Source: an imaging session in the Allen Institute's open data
# A familiar picture in primary visual cortex: few cells, taking turns, swayed by where the eye points

This mouse had seen the same eight photographs in 27 earlier sessions. Each now flashed hundreds of times more, always at the same place on the screen. One might expect its visual cortex to answer each picture with a fixed set of cells. It did not, for two reasons.

First, the set changed within each flash cycle. Nearly half of the cells that signalled a picture were most active after it had vanished. Second, the set changed from flash to flash, partly because the mouse's eye kept jumping and drifting. Among cells answering a picture's arrival or departure, eye position typically predicted a seventh of the response variance and at best two thirds, far more than running or arousal did. It also largely predicted which cells sharing a picture fluctuated together. Meanwhile most cells stayed almost silent for the whole hour, and many of them came alive when a film was shown.

## The circuit and the experiment

Excitatory neurons in layer 2/3 of primary visual cortex combine input from small regions of the retina, relayed through the thalamus and layer 4. They excite one another, are held in check by local inhibitory cells, and project to higher visual areas. Here 421 of them were imaged 175 µm deep, in a field of about 350 by 400 µm, in a 141-day-old female mouse from the Allen Institute's Visual Behavior project.

The cells expressed the slow calcium indicator GCaMP6s. "Activity" below means newly added fluorescence, allowing for the indicator's decay and for the glow of the surrounding axons and dendrites, the neuropil. It is a stand-in for firing. Neuropil responses began within about 65 ms of picture onset, as expected if stimulus and imaging clocks agree.

A picture appeared for 250 ms, followed by 500 ms of grey, over and over. The mouse earned water by licking when the picture changed, and licking early postponed the change. Occasionally a flash was omitted. Five minutes of grey came before and after the hour-long task, and then a 30-second film played ten times. The mouse worked for the first 58 minutes and caught 114 of 155 changes. It ran 90% of that time, braking to lick about every five seconds, mostly too early.

## 1. Half of the picture cells answer after the picture has gone

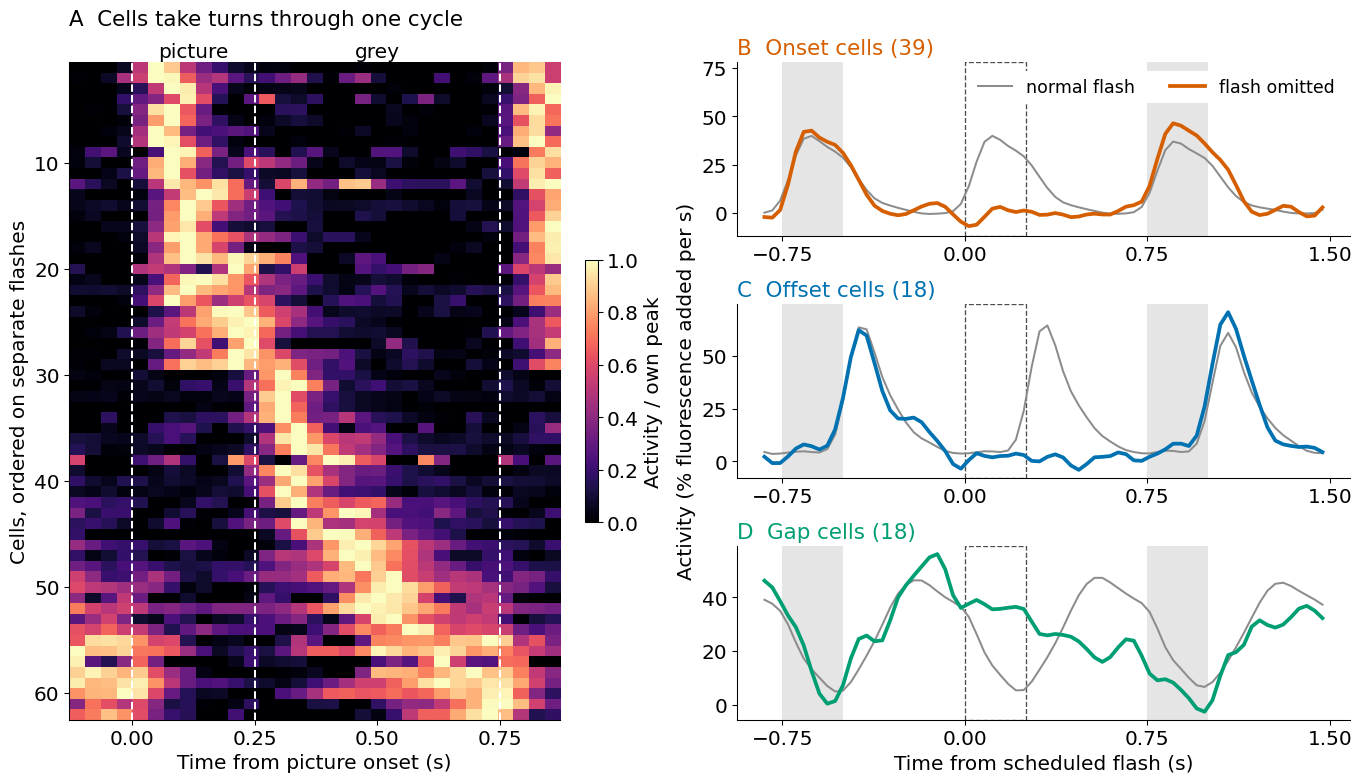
Only 75 cells (18%) clearly preferred a picture, meaning that they beat shuffled picture labels and added at least 3% more fluorescence per flash than for a typical picture. Of these, 62 did so on ordinary repeats (panel A) and 13 only on a picture's first flash. A looser criterion admits about 30% of cells. Tuning was narrow: in 50 of the 62, the second-best picture gave less than half the best response. Cells sharing a preference lay no closer together than other picture cells.

The 75 cells fell into three timing groups. Thirty-nine onset cells peaked while the picture was visible, typically 110 ms after it appeared. Eighteen offset cells peaked about 90 ms after it disappeared, and gave only a tenth as much while it was on. Eighteen gap cells peaked about 320 ms into the grey and were quietest during the flash. The names divide what is partly a continuum, but timing was a stable trait: 55 of the 62 cells kept their group between the two halves of the task.

On repeats, 59% of these cells' picture-specific activity fell in the grey interval. The population identified the picture on 66% of held-out flashes while it was visible, 62% just after it vanished and 35% in the last 200 ms of grey, where chance is 12.5%. Lingering indicator alone cannot explain this, since the late cells' fluorescence rose during the grey. Their timing also held on flashes without licks.

The probable mechanism for offset cells is simple. When a dark patch returns to grey, that part of the retina sees brightening, and the reverse holds for a bright patch. A picture's disappearance is therefore a second stimulus, roughly its negative, and suits different cells. Eight of the 18 offset cells preferred the same photograph, perhaps because it put strong contrast in this part of the visual field. With only one flash duration, a true offset response cannot be formally separated from a long fixed delay.

## 2. Gap cells carry a fading trace of the last picture into a missing flash

When a flash was omitted, onset and offset cells did essentially nothing (panels B and C above). They needed a real picture and did not follow the rhythm alone. Gap cells kept going (panel D). Over the omitted cycle their fluorescence held at a median 91% of its starting level, while that of the other two groups decayed to 67%.

This activity depended on what had been shown. It was twice as large after a gap cell's preferred picture as after other pictures, and 14 of 18 cells showed a difference in that direction. It faded, falling to about 40% of its earlier rate by the time the next flash arrived, 1.25 seconds after the last picture ended. By then the preference was no longer reliable.

It did not look like surprise. At most ten of the 421 cells, and by stricter tests about one, were significantly more active during omissions than in the grey just before. Gap cells as a group simply continued until a picture interrupted them. They were also the most active group on the long grey screens, with a median of 0.8 to 0.9 large calcium transients (rises of at least 20%) per minute, against 0 to 0.4 for the other groups.

Electrical recordings in this task likewise found that visual cortical firing continues through omissions without a distinct response, although that study could not read the picture's identity from it (Science Advances, 2025, PMC12094227). Inhibitory VIP cells, which can release excitatory cells from other inhibition, are known to ramp up between familiar pictures (eLife, 2020, PMC7043888). One guess is that gap cells combine such a release with a picture-specific rebound or afterimage. Nothing here shows that the mouse uses this trace as a memory.

## 3. Eye position shifts which cells answer

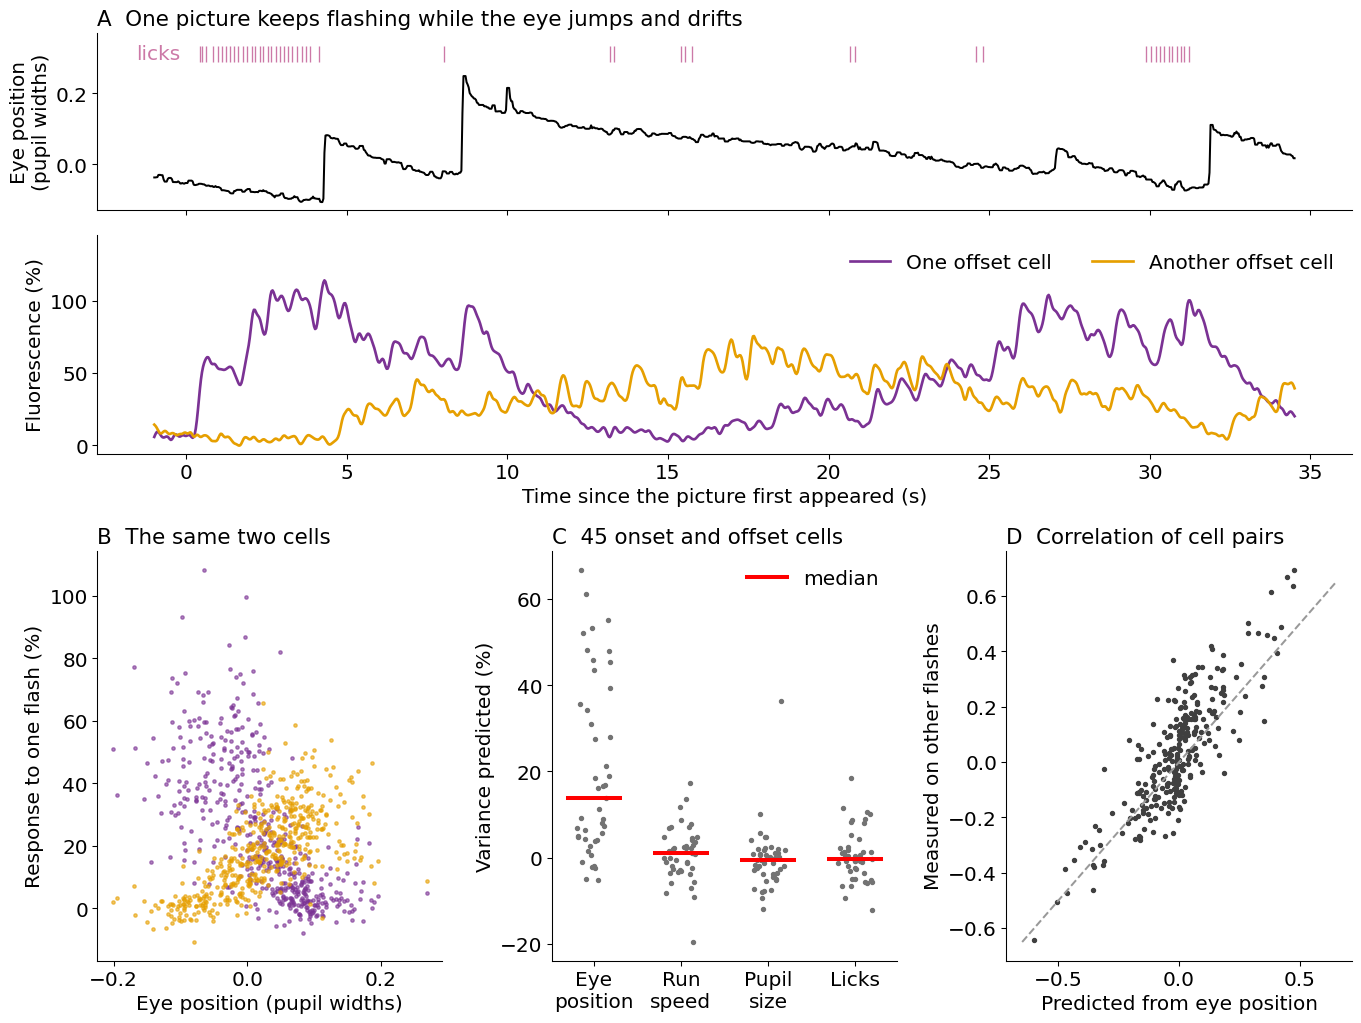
The mouse's head was fixed but its eye was not. It made 687 quick horizontal jumps during the working period, 79% of them in the same direction, and slid slowly back between them (panel A). The jumps were tied to the task routine. Some 43% came 0.25 to 1 second after the latest lick, as the mouse resumed running, against 14% expected by chance. The excursions were modest, with nine tenths of eye positions falling within about 0.3 of a pupil's width.

That was enough to switch some cells on and off. Of the 45 onset and offset cells that responded to repeats, 44 depended significantly on horizontal eye position. At its worst quarter of eye positions, the median cell gave only 25% of its response at its best quarter. About half favoured each side. Panels A and B show two strong examples that prefer the same picture and hand it back and forth as the eye moves.

On held-out flashes, eye position predicted a median 14% of these cells' response variance, more than 25% in 16 cells, and 67% in the best (panel C). Running speed, pupil size, licking together with brain motion, elapsed time and neuropil each predicted a median of less than 2%. Eye position kept nearly all its predictive power when the behavioural measures and time were accounted for first. The comparison has a limit: this mouse was almost always running and alert, so arousal had little room to act. Gap cells were the exception, with a median of under 1% predicted by the eye.

The likely mechanism is optical. A receptive field is fixed to the retina, so an eye movement slides a different piece of the photograph into it. A narrowly tuned cell then gains or loses its feature. The dependence largely vanished during pictures a cell ignored, which argues against a movement artefact or a direct motor drive. An internal eye-position signal that scales visual responses remains possible. Where a cell also answered a second picture with a clear side preference, that preference reversed in two cases, as the optical account allows, but stayed the same in nine.

## 4. Cells that fluctuate together mostly share a preferred eye position

Cells that rise and fall together across identical stimuli are often read as a connected assembly. Among 274 pairs preferring the same picture, the mean flash-to-flash correlation was only 0.02. That average hid strong partnerships and strong oppositions, from +0.68 to −0.63. Correlation depended little on the distance between the cells.

The eye explained most of this structure. Pairs favouring the same side correlated at +0.17 on average, and pairs favouring opposite sides at −0.11. Each cell's dependence on eye position, measured on half the data, predicted the pair correlations in the other half with a correlation of 0.84 (panel D above). Removing the eye's contribution cut the variance among pair correlations by about 70%, and the average opposition disappeared. On a grey screen, where eye movements change little on the retina, the spread of the correlations shrank to a third, though many of these cells were then barely active.

What looks like two assemblies inhibiting each other is therefore most simply two sets of receptive fields taking turns over a picture. A small positive correlation of 0.04 remained, which could reflect local connections, common input or imperfect eye tracking. A preprint on marmoset visual cortex similarly attributes nearly all shared variability under flashed natural images to small eye movements (bioRxiv, PMC13738441). This session suggests that the same issue can matter greatly in a head-fixed mouse.

## 5. A change boosts onset cells for one flash, and late cells weaken with the lick

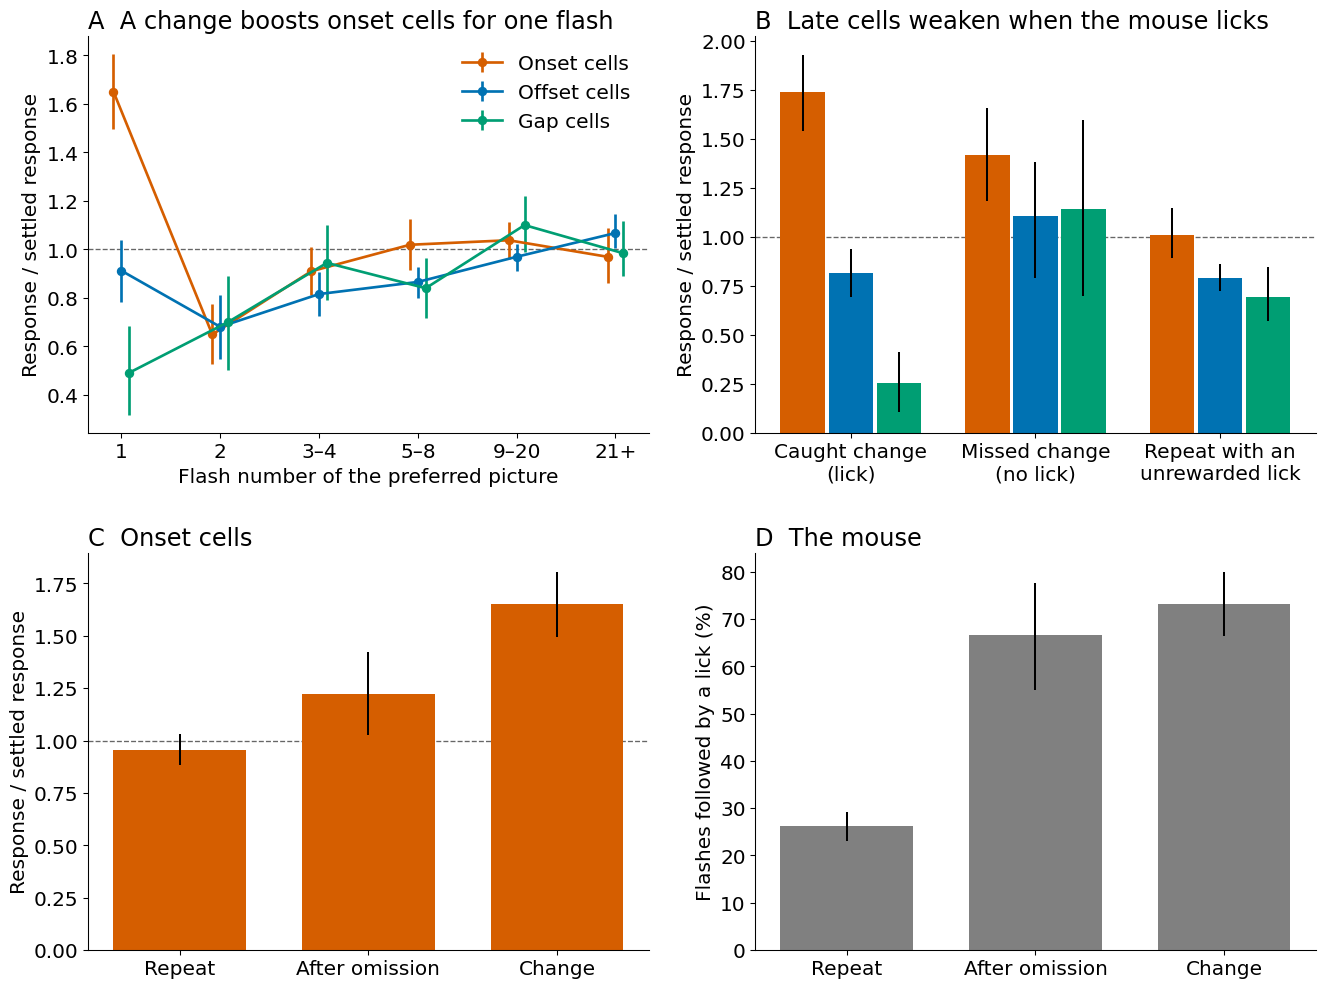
When their preferred picture replaced another, onset cells responded 1.65 times as strongly as on settled repeats, meaning the fifth flash onward (95% interval 1.5 to 1.8). That is for cells that also answer repeats; including those picked out by their first flash alone raises it to nearly 2. By the third or fourth flash they were near their settled level, and they stayed there beyond the twentieth (panel A).

The boost survived accounting for eye position, but its size depends on how firing is inferred. A conservative estimate that counts only clear calcium events gave just 1.1 to 1.3. The probable cause is fast adaptation of the inputs that a picture uses. If so, an eye jump that brings an old picture's feature onto a rested cell might also boost it, but such jumps had no reliable effect here.

Offset cells gave 0.9 times their settled response to a change, and gap cells only 0.5. These cells, however, are active just as the mouse brakes and licks, about 0.4 seconds after the picture appears. On caught changes they gave 0.8 and 0.26, whereas on missed changes both gave a little over 1, with wide uncertainty (panel B). Even an unrewarded lick at an ordinary repeat lowered them, to 0.8 and 0.7. Their weak answer to a change thus goes with the mouse's action, and need not mean that they adapt differently.

Onset cells weakened one flash later, while the mouse drank. After a rewarded change they dropped to half their settled level, against 0.9 after a missed change and 1.0 after an unrewarded lick. Counting only clear calcium events shows a dip after misses too, though a smaller one. Part of what looks like adaptation on the second flash thus goes with drinking. Slower running, a shift in brain state and tissue movement during licking cannot be separated here.

## 6. Onset cells only partly match the mouse's choices

The mouse treated the flash after an omission almost as a change. When it had gone at least three seconds without licking, it licked at 26% of ordinary repeats and 4% of omissions, but at about two thirds of flashes following an omission. Real changes drew 74% (panel D above).

Its errors were also lopsided. Four pictures were easy targets, caught 85 to 95% of the time, and four were hard, caught 45 to 63% of the time. Changes from a hard picture to an easy one were caught 44 times in 45, and the reverse changes only 18 times in 45. Counting every omission after which the mouse was not already licking, the same easy pictures drew twice as many licks on their return, 64% against 32%. The mouse behaved as though it licked at a sudden rise in some signal, which certain pictures drive better than others.

A published model based on synaptic depression produces both kinds of error (PLoS Computational Biology, 2021, PMC8480767). The onset cells here were only a loose match for that signal. After an omission they recovered to just 1.2 times their settled response (panel C; interval about 1.0 to 1.4), and they were no more active on repeats that drew a mistaken lick. They responded somewhat more to caught than to missed changes, at 1.7 against 1.4 times. Most misses involved the hard pictures, however, and the difference was unreliable once the picture was taken into account. Nor did the easy pictures consistently drive them harder.

The neuropil came closer. Its early response rose 1.9-fold after an omission and 2.6-fold at a change, though it too failed to distinguish caught from missed changes reliably. The decision may draw on many weakly driven cells, or on other parts of the visual field. This small patch registered changes even when the mouse did not act on them.

## 7. Many silent cells can see

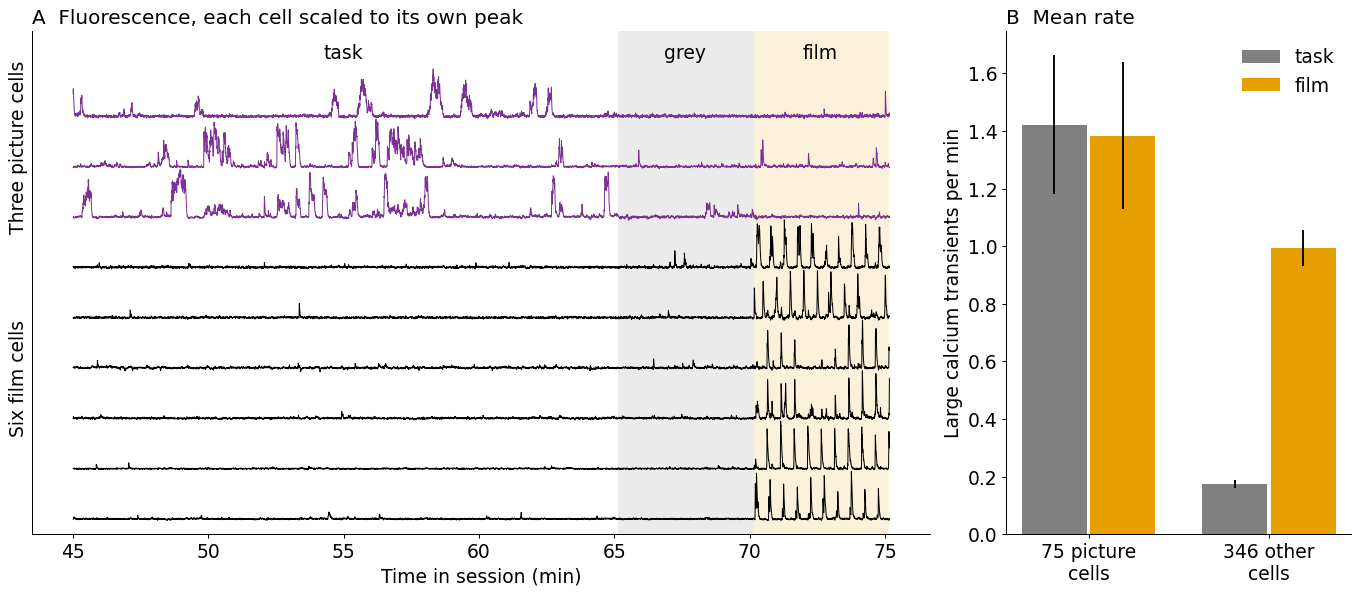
The median cell produced just seven large transients in the whole task hour, though isolated spikes would escape this count. The busiest tenth of cells produced 61% of the transients. In a typical five minutes of the task, 46% of cells produced at least one. On the grey screen that followed, about 60% did, and in the five minutes of film, 82%.

The film drove 133 cells (32%) at repeatable moments. Sixty-nine of them had produced ten or fewer large transients during the entire task, and they made up over a quarter of all such quiet cells. Panel A shows six especially reliable ones. Being a picture cell did not make a cell more likely to follow the film: 26 cells did both, against 24 expected by chance. The picture cells' mean rate was unchanged, while that of the other 346 rose from 0.17 to 0.99 transients per minute (panel B).

Running does not explain the rise, which appeared both while the mouse ran and while it stood. Some of it came before the film, however. Those cells' rate doubled once the mouse stopped working, with the pictures still flashing. It reached 0.47 per minute on the grey screen after the task, compared with 0.15 on the grey screen before it, and the pupil was widest during the film. A change of state probably contributed, but it cannot give different cells different repeatable moments in the film.

The simplest explanation is selectivity. Eight still pictures offer a receptive field few patterns, whereas a film offers many, with motion. Other work shows that familiar pictures recruit fewer excitatory cells than novel ones (eLife, 2020, PMC7043888), and that the most superficial cells are the least often responsive (eNeuro, 2020, PMC7092962). Both may add to the silence, but this session had no novel pictures or second depth with which to test them.

## What this patch of cortex tells the rest of the brain

In this one mouse, a well-learned picture still seemed to be represented in terms of the retina. A handful of cells reported its arrival, others its departure, and others a fading trace of it. Eye movements shifted the balance within the first two groups every few seconds. Any circuit reading these cells must therefore tell a changed picture from a moved eye. One untested possibility is that this mouse's routine eased the problem, since many of its eye jumps came just after a lick, when it was least likely to lick again.

